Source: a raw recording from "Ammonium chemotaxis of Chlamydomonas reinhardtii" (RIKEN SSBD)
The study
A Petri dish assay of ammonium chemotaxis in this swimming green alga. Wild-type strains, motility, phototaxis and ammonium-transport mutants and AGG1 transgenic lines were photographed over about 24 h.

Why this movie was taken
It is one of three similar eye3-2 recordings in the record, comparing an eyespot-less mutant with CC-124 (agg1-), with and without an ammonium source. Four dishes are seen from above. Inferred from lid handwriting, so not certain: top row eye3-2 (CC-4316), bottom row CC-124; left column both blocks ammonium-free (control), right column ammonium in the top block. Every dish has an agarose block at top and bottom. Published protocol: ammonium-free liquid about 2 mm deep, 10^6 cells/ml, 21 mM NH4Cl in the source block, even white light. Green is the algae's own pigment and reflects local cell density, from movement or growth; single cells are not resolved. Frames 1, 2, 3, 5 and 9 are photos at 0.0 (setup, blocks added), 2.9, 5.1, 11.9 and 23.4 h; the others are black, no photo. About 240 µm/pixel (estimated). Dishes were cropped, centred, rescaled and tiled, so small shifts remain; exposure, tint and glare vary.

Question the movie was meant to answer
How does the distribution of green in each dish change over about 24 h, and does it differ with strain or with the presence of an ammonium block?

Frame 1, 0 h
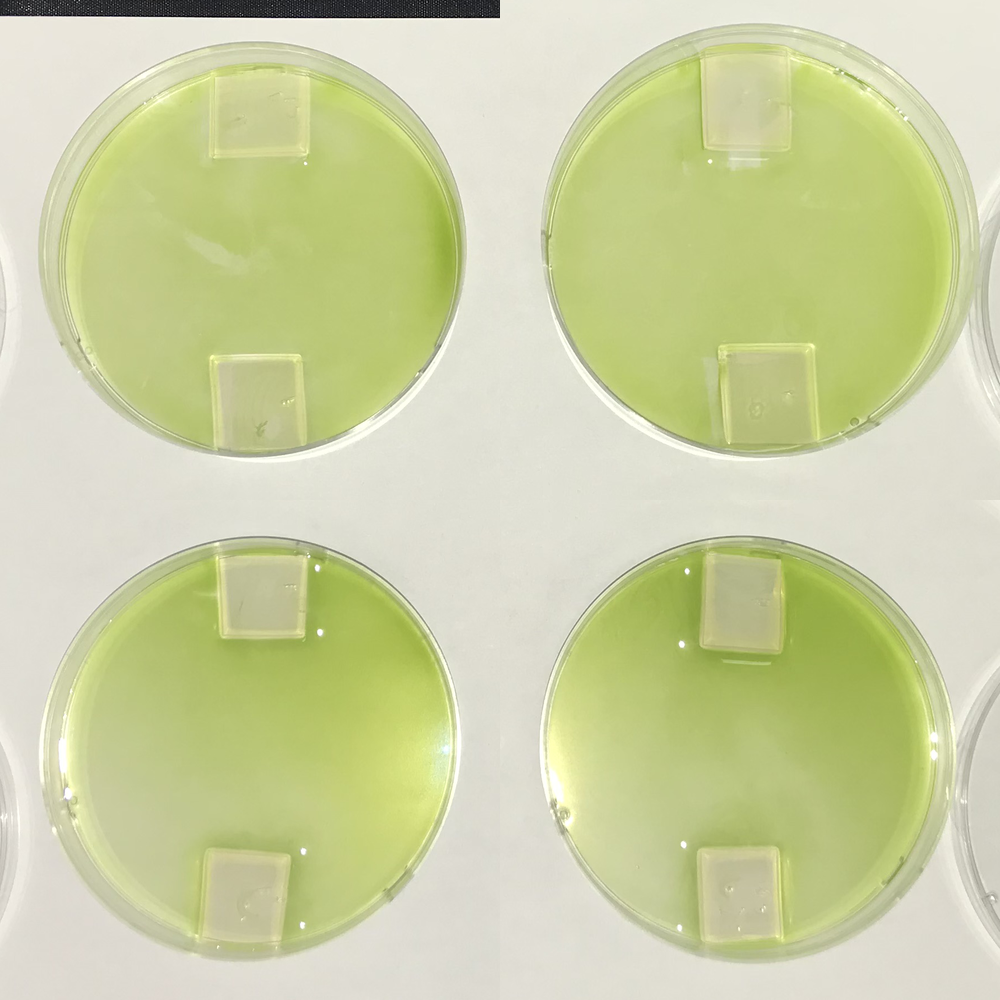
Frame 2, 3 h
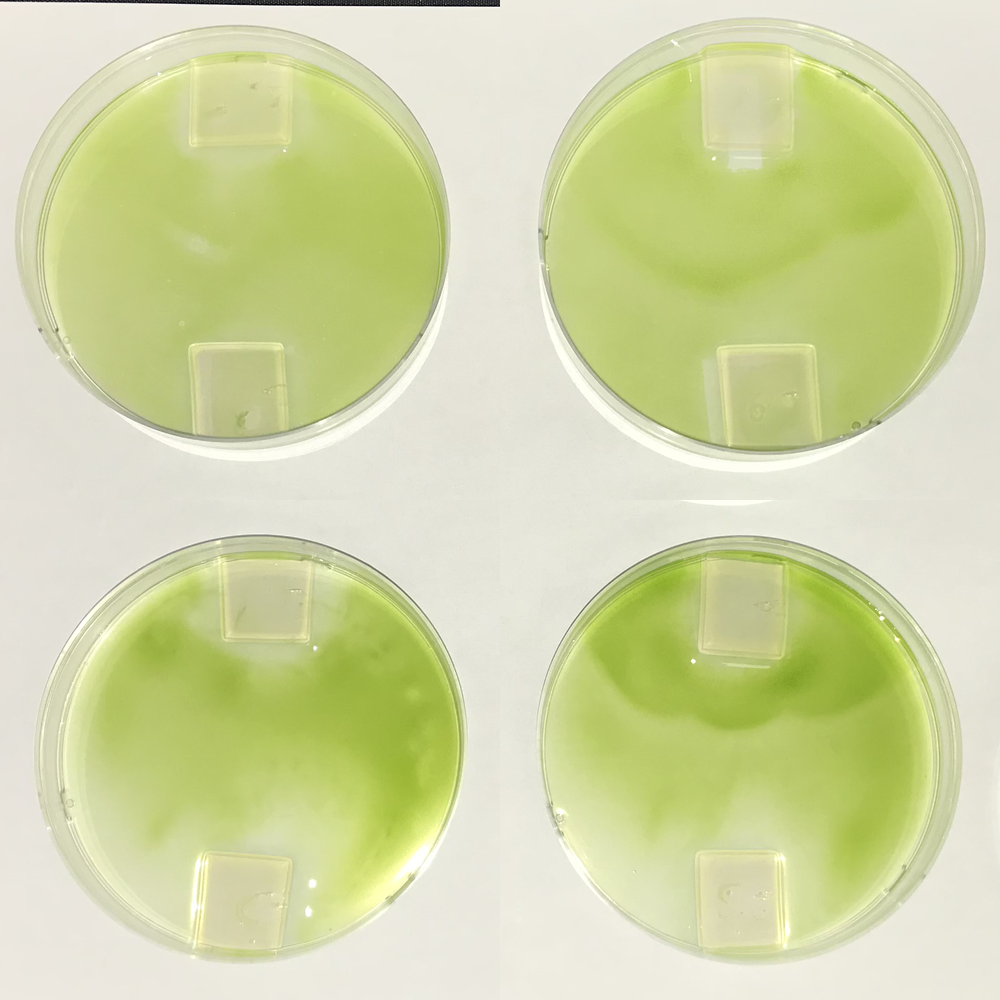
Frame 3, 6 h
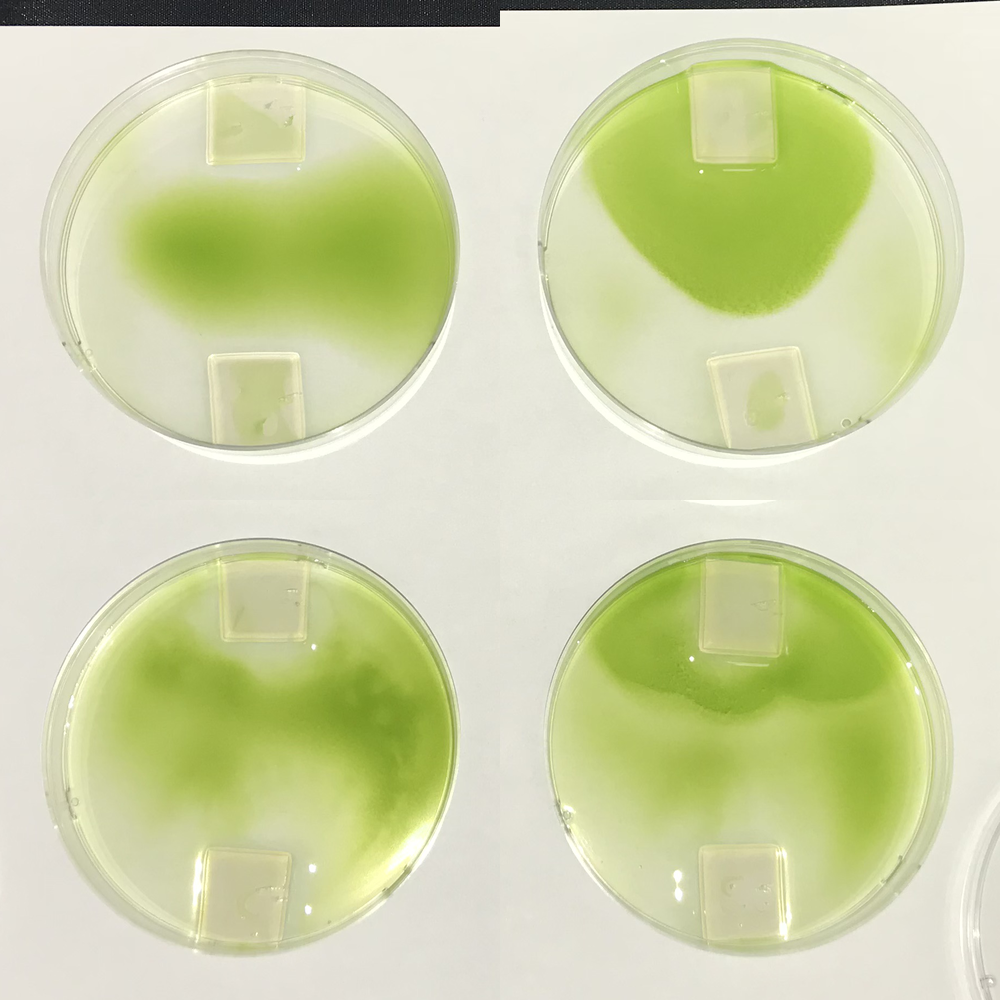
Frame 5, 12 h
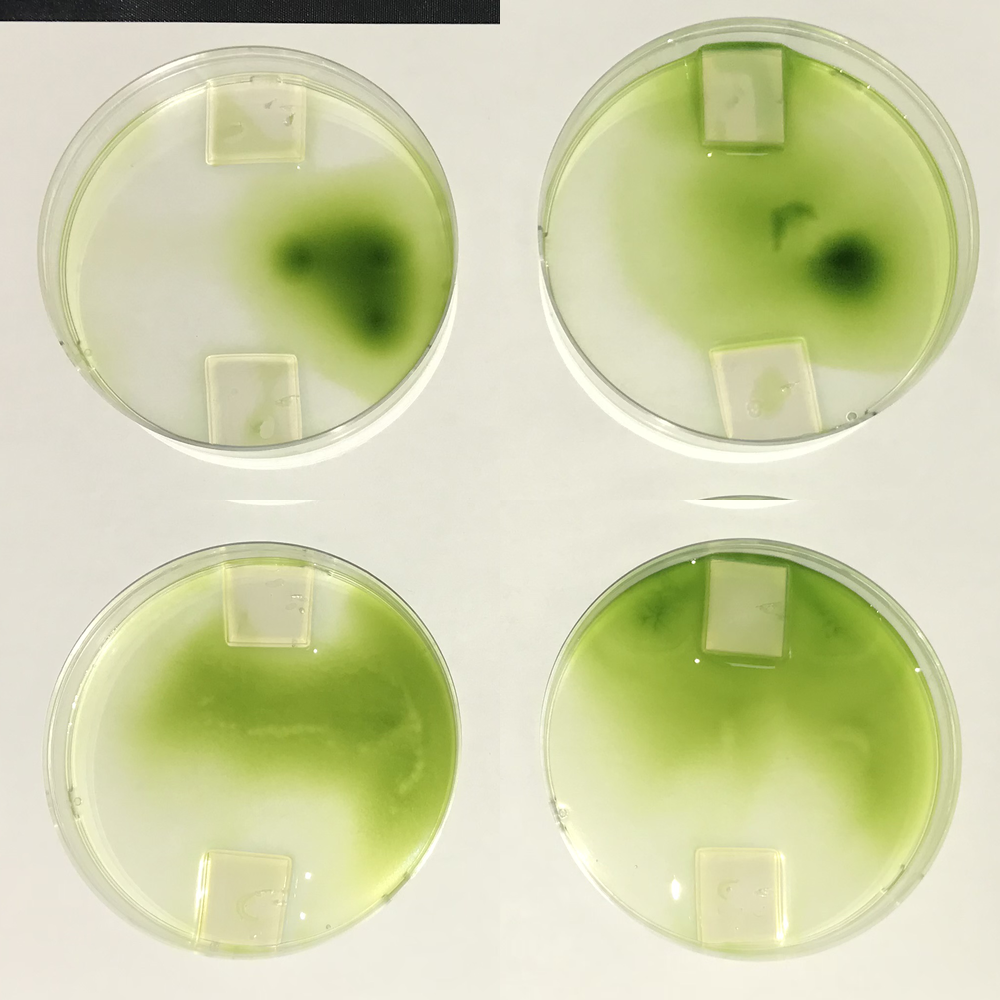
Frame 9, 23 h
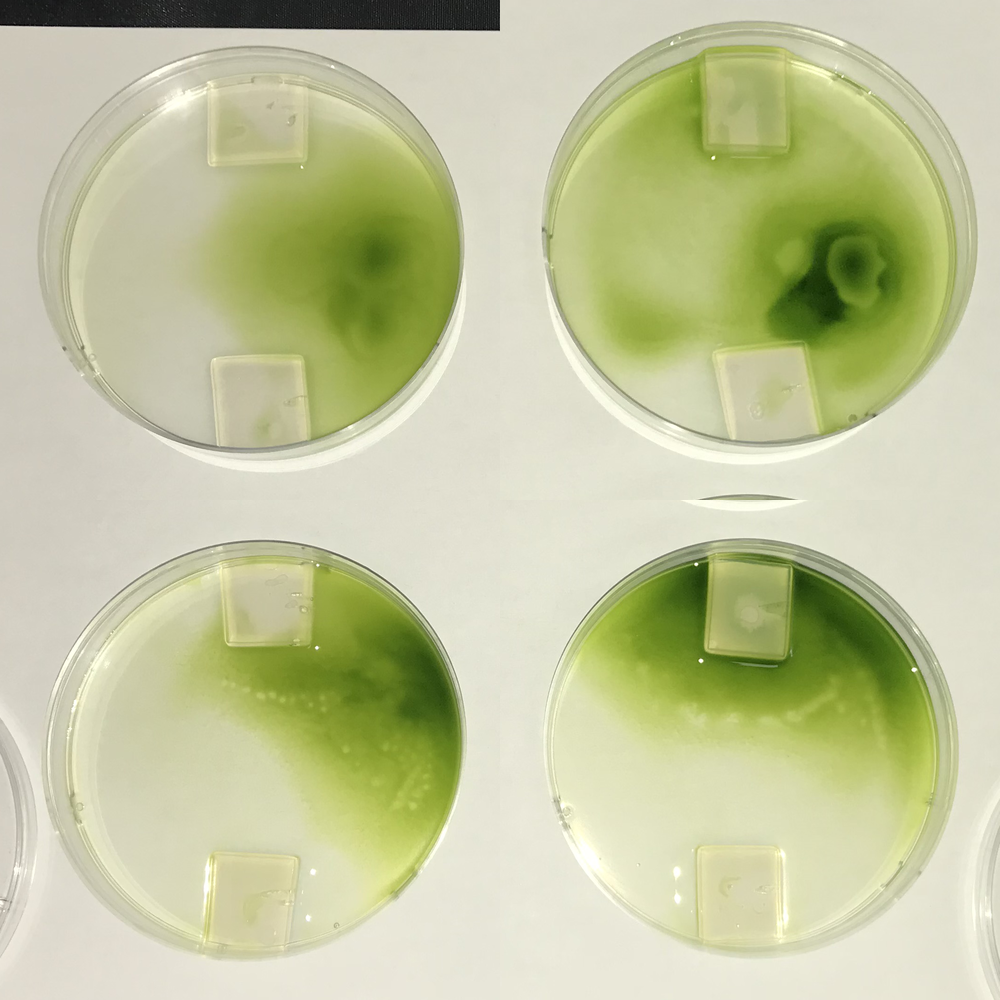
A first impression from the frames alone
Opposite late fates at the same ammonium source: eye3-2 disperses while CC-124 keeps condensing. Seen: eye3-2 is almost entirely inside the source zone at about 5 h but spread through most of the dish by 23 h. CC-124 rises from about a quarter to nearly half of the signal around the source. The late contrast recurs in the other two recordings. Inference: the stronger early gatherer may deplete the ammonium or satisfy its nitrogen need sooner, so the response ends itself. A circadian change is also possible, since ammonium chemotaxis in Chlamydomonas is known to be rhythmic, but a shared clock would have to run differently in the two strains. Background differences between strains, including AGG1, could matter as much as the eyespot.

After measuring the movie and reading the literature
Eyespot-less algae mostly leave ammonium; CC-124 stays
In three of three recordings, swimming algae probably lacking an eyespot gathered around an ammonium source for some hours and then mostly lost that bias, filling the dish and clumping in its middle, while the comparison strain stayed piled up at the source for a day.

The cause is untested: ammonium was not measured, the source was not renewed, and no rescued or AGG1-matched strain is in these films. What can be said concerns where the green goes.

Seen, in 3 of 3 recordings: given the same source, probable eye3-2 gathers and then mostly loses its bias, while probable CC-124 stays. The source-side share of pigment falls from 0.40-0.46 to 0.22-0.25 in eye3-2 and rises from 0.45-0.56 to 0.69-0.77 in CC-124, in every mask, offset and channel tried. A ring index close to the published one falls to 1.16-1.28 in eye3-2 and ends at 4.9-8.7 in CC-124.

Several measurements narrow this. CC-124 controls, without ammonium, also drift upward in 3 of 3, accounting for about half or more of the rise in top share; near the block itself the ammonium excess is clearer. After 12 h the CC-124 index rises in only one of three, so 'stays condensed' is safer than 'keeps condensing'. eye3-2 keeps some excess at the source block's flanks (1.9-3.1). Beside the source its pigment clearly falls in only one of three dishes; otherwise the far side fills in. It also does not simply disperse: all three dishes end with a dense mid-dish clump on a haze.

My reading, about 40% likely, is that the cue weakens as ammonium spreads and each strain follows its own ammonium-independent habit. eye3-2 controls clump anyway, CC-124 controls drift up anyway, and the eye3-2 zone spreads down the dish by 10-12.6 h. Against it, the late eye3-2 clumps sit nearer the centre than the control clumps, one recording does not return towards its control map, CC-124 still exceeds its control, and the authors infer a gradient for 24 h. Growth and mixing alone remain a serious rival.

The first reader's satiety idea is possible but untested; bulk depletion looks unlikely from the block's roughly 17 umol (inference). Which strain gathers more strongly early depends on the index. A clock is weakly supported, since the authors saw no significant day/night difference. Gamete-type loss of attraction is known but untested here.

The nearest paper, PMC10319813, reports eye3-2 as normally chemotactic after 6 h and CC-124 as staying. What is left as new is the late eye3-2 loss, absent from the text read but possibly visible or plotted in Supplemental Fig. S7, which I could not see. The strains differ in more than the eyespot, so no gene is credited, and strain names rest on handwriting.

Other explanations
(a) Nitrogen satisfaction or loss of sensitivity, faster in eye3-2: about 20%. For: loss follows gathering; pigment rises in ammonium dishes (last mean OD 0.35, 0.34, 0.38 vs controls 0.24, 0.23, 0.28). Against: CC-124 gains similar pigment (0.33, 0.35, 0.31) without losing bias. Whether eye3-2 is the stronger early gatherer depends on the index: the ring favours eye3-2 in main and other3 (3.25 vs 2.30, 2.62 vs 2.09) but CC-124 in other2 at 10 h (2.42 vs 3.67), while the front band favours CC-124 in other3 (1.79 vs 2.47).

(b) Bulk ammonium depletion: about 5%. Block holds about 17 umol (inference from Methods); 10^7 cells at an assumed 1-3 pg N need about 1-2 umol per starting biomass. Local depletion not excluded.

(c) Growth and mixing dilute the bias: about 20%. For: source-side OD barely changes in main and other3, the far side fills in. Against: OD falls 0.657>0.260 in other2, and a clump appears off-source in 3/3.

(d) Gamete-type switch-off by nitrogen lack plus blue light (PMC4844308): about 5%. For: ammonium-free start in white light. Against: cells near the source have ammonium; CC-124 stays.

(e) Circadian: about 5%. Source paper found no significant day/night difference under continuous light.

(f) Contrast is an artefact or general lateral light bias: about 5%. Uneven light may explain part of CC-124's upward drift (controls) but not the eye3-2 gather-and-leave sequence. Swapped labels would only exchange the names.

Mating type, AGG1 and other background differences cut across all of these.

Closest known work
Nearest: PMC10319813 (opened): same assay and strains, probably the same photos. Same: early eye3-2 attraction, lasting CC-124 accumulation. Left as new relative to the text read: the late loss of most eye3-2 bias and the mid-dish clump; these may already be visible or plotted in its Fig. S7.
PMC11621555 (opened, passages): lane assay; phototaxis-defective ptx1 and ChR double knockout respond normally; gametes lose ammonium sensitivity. No eye3-2 or late fate in the passages read.
PMC4844308 (opened, passages): gametes lose ammonium/nitrate/nitrite attraction through nitrogen lack and light. Same: a known way attraction ends. Differs: short capillary assays in darkness, no eye3-2.
PMC4794234 (opened, passages): self-generated gradients by attractant breakdown, other cells; related to depletion only.
PMC7619489 (opened, passages): eyeless mutants can reverse phototaxis sign; relevant to stray light bias.
PMC3276157 (opened, passages): eye3 mutants lack eyespots, no phototaxis in low light; no chemotaxis in the passages read.

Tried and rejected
Automatic rim fitting locked onto the lid in several frames; fixed ellipses with offset tests were used. The connected-zone measure fails when the zone fragments (zero for several eye3-2 times) and was used only for the first gathering photo. Indices disagreed between checks, so a ring, front-band and flank comparison was run: complete loss of eye3-2 bias was rejected, residual kept. Simple dispersal to evenness rejected. Clean return to control pattern not found in other3. t=0 CC-124 ratios of 1.6-1.8 show shading or glare bias.

Could processing have made it? Single photos, no projection or averaging. Cropping and rescaling shifts were covered by offset tests. Exposure and tint vary; OD is paper-referenced and gamma is assumed, so absolute OD is approximate. No near-black pixels found, but dense pigment is still compressed. Only five photos per dish, at unequal times, so the turning point is unresolved. None of this would give opposite signs in two dishes of the same photo, three times. Searches for late loss or off-source clumping gave no match; a check only the gamete lead.

